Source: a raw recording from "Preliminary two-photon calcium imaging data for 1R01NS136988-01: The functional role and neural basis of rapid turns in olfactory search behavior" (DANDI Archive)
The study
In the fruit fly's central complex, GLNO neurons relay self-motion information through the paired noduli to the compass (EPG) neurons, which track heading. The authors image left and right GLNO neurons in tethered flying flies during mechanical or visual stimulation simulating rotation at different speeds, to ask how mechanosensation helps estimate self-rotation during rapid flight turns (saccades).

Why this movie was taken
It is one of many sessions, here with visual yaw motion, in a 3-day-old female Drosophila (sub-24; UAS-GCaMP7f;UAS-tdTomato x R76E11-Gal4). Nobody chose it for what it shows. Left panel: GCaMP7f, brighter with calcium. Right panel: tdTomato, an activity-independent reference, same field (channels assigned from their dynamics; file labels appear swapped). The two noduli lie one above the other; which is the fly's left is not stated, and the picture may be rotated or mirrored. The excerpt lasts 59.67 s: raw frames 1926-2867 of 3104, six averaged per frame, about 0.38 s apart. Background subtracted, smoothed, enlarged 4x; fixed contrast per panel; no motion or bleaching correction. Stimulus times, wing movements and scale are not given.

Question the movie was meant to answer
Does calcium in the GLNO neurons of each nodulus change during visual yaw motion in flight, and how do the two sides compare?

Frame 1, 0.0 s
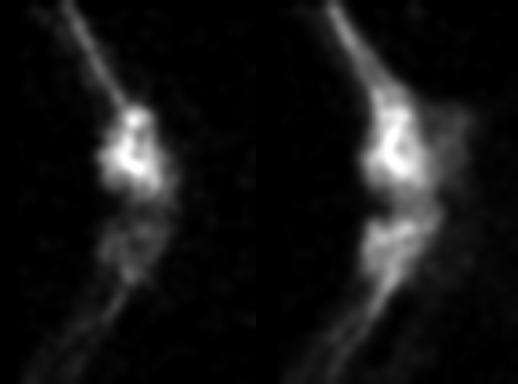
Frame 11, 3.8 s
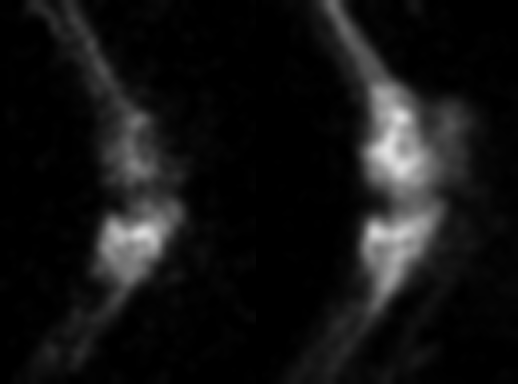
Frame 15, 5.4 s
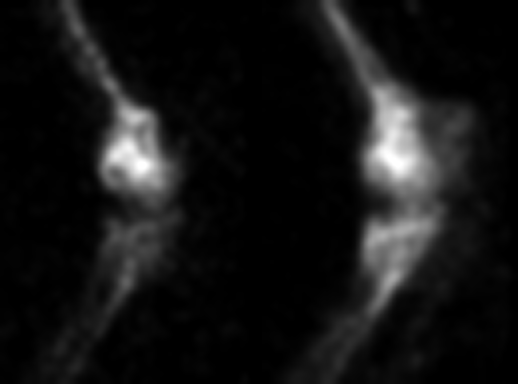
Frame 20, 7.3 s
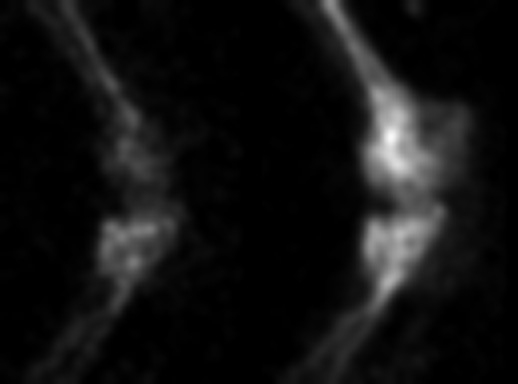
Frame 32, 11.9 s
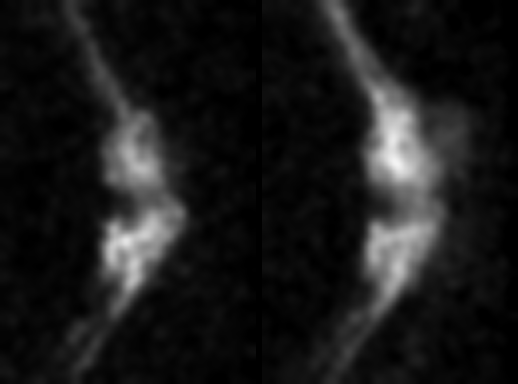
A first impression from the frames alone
Irregular, nearly zero-sum alternation of GLNO calcium between the two sides, with leads lasting from a fraction of a second to about five seconds. Seen: GCaMP7f moves in opposite directions in the two noduli. The notes count 29 lead changes and r about -0.85. Lead durations are very uneven, while tdTomato keeps both shapes and changes far less. Established: PEN calcium in walking flies flips between the noduli with turns, even in darkness. Inference: a simple periodic yaw stimulus would be expected to give regular leads. The irregularity therefore suggests a random or closed-loop stimulus, or a self-generated turning signal carried by the GLNO input itself. The second option would matter because GLNO would then report intended or executed turns as well as visual rotation.

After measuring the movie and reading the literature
Irregular left-right brain flips hide a 12.5-second rhythm
In flying flies, nerve endings that feed the brain's compass brighten on one side or the other in an uneven seesaw, and in four of the five flies recorded with moving visual scenes part of that seesaw repeats about every 12.5 seconds, probably because of the experimenters' stimulus, although its timing was not available to check.

GLNO neurons bring self-motion signals into the noduli, where they contact PEN neurons that move the fly's compass. The decisive test, alignment to the display and wings, cannot be run because those traces are missing. What follows is therefore a description of the signal, with its cause inferred.

The seesaw is real. In the main movie the two sides correlate at -0.85, and the lead changes 29 times at uneven intervals. Separate halves of each terminal name the same leading side in 99.4% of frames, and the axon difference follows. All 6 of 6 movies show opposite movement, including the one with mechanical stimulation. Averaging six raw frames limits how short a lead can be seen, but cannot create the opposition. The red channel is slightly contaminated by green, and image shift correlates modestly with the signal; neither seems large enough to make it.

The first reader treated the unevenness as evidence against a simple periodic stimulus. That inference is only partly sound. In 4 of 5 visual flies the side difference contains a cycle of about 12.5 s. Choosing the best four of five flies in the surrogates as well, a shared period this strong never arose in 1500 autoregressive sets or in 1500 sets that shuffled the observed leads. A period taken from the other flies also worked in each of the four held-out animals (p at most 0.002). A 60 s clip contains under five cycles, but surrogates of the same length do not reproduce the result. The fifth visual fly lacks the cycle and leans towards 9.5 s; the mechanosensory fly shows no significant 12.5 s component.

A programmed visual cycle is the likeliest source. The sharper prediction, a shared phase from recording start, was not established: a pooled fit favoured it (p about 0.01-0.03 in the four flies), but direct phase locking did not (p 0.079, or 0.27 allowing for the choice of flies), and free alignment reversed two flies. A biological rhythm of similar period therefore remains possible.

The cycle is also not the whole signal. It leaves 30-59% of the variance in these four flies, and names the leading side in 71-88% of frames. Self-generated turns would explain the remainder, and so would variable responses, several stimulus speeds or a closed-loop component. Tests for a shared residual sequence were negative but weak.

The nearest result I opened is PEN calcium flip-flopping between noduli during turns in walking flies. What is left is the same antagonism on the GLNO input side in flight, and a warning: uneven leads do not rule out a periodic drive.

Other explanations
(a) Wholly random stimulus: hard to reconcile with the common period in 4 of 5 visual flies. A random or multi-speed component added to a cycle is not excluded; about 25% for the remainder.
(b) Variable neural response to a fixed cyclic stimulus, without extra turns: not tested; about 20% for the remainder.
(c) Closed-loop display: would not by itself give four flies one period; could shape the remainder, about 10%.
(d) Intrinsic slow rhythm or rhythmic behaviour of about 12.5 s: a common phase would argue against this, but phase locking is not significant, so it stays open for the cycle; about 15%. Against: absence in 16171147 and in the mechanosensory fly, and the tight 12.3-12.75 s range.
(e) Excerpting: the 60 s clip holds under five cycles, and 12 s is one fifth of it. Surrogates had the same length and did not reproduce the shared period, so the excerpt is unlikely to cause it, but period precision is poor.
(f) Six-frame averaging: cannot create antiphase leads, but can merge or hide swaps shorter than about 0.4 s and alters the count.
(g) Motion or stabilisation: image shift correlates with side difference at r = -0.44 in the main fly (-0.22 after removing the cycle), with inconsistent sign elsewhere; residual vertical shift correlates at 0.31 here and up to 0.67 in 16171157. Residual movement is small (0.8 display px SD here) and the r = 0.89 axon agreement argues against an artefact; under 3%. Asymmetric bleed-through could itself move the registration.
(h) Plane choice: one imaging plane; a projection effect across depth cannot be examined but would not make two fixed regions move oppositely.

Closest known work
Nearest: PMC5440168 (opened). P-EN calcium in walking flies in darkness shows 'an apparent flip-flopping of activity between the two noduli' with turns; side difference follows angular velocity (R = 0.65, 10 flies); about 150 ms latency suggests proprioception rather than efference. Same: antiphase nodulus calcium. Differs: P-EN rather than GLNO, walking rather than flight, turns measured. Left as new: the same push-pull pattern at the GLNO input in 6 of 6 tethered-flight movies, and a 12.5 s component in 4 of 5 visual flies, probably experimental.
PMC9477501 (opened): GLNO provides input to PEN; also cites differential nodulus activity of some PFN neurons with turning in flight (Shiozaki et al. 2020, not opened).
PMC10175609 (opened): locust columnar nodulus neurons tuned to simulated turn direction; asymmetric GLNO/TN input proposed.
PMC6283239 (opened): anatomy of the NO1 neuron shown from line R76E11.
PMC9523382 (opened): HS cells and efference copy. PMC10115446 (opened): bar tracking, not relevant.
No GLNO calcium recording turned up in ten searches of open papers; closed papers and many preprints were not covered.

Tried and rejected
Shared phase from recording start: suggestive in one test, not significant in a direct one; claim dropped.
'29 flips against 9.5 expected': unfair as evidence for extra turns, since the three-harmonic cycle itself gives 19 flips in the main movie. In the other three it gives 9-10 against 17-32 seen.
A shared residual sequence: residual correlations in overlapping time were -0.24, -0.36, -0.29, -0.13, +0.23 and -0.02 (the last over 5 s), mixed in sign; no common line (p 0.97; the same search on the whole signal finds 12.5 s at p 0.022). Low power, so fly-specificity is not proved.
Best-lag pairwise matches (|r| 0.50-0.64 among the four, p 0-0.033; not significant for pairs with 16171147) allow free sign and lag, so they support only a common period.
Image shift as a behaviour readout: weak, inconsistent sign. Periods near 4*pi s: precision too low to claim.

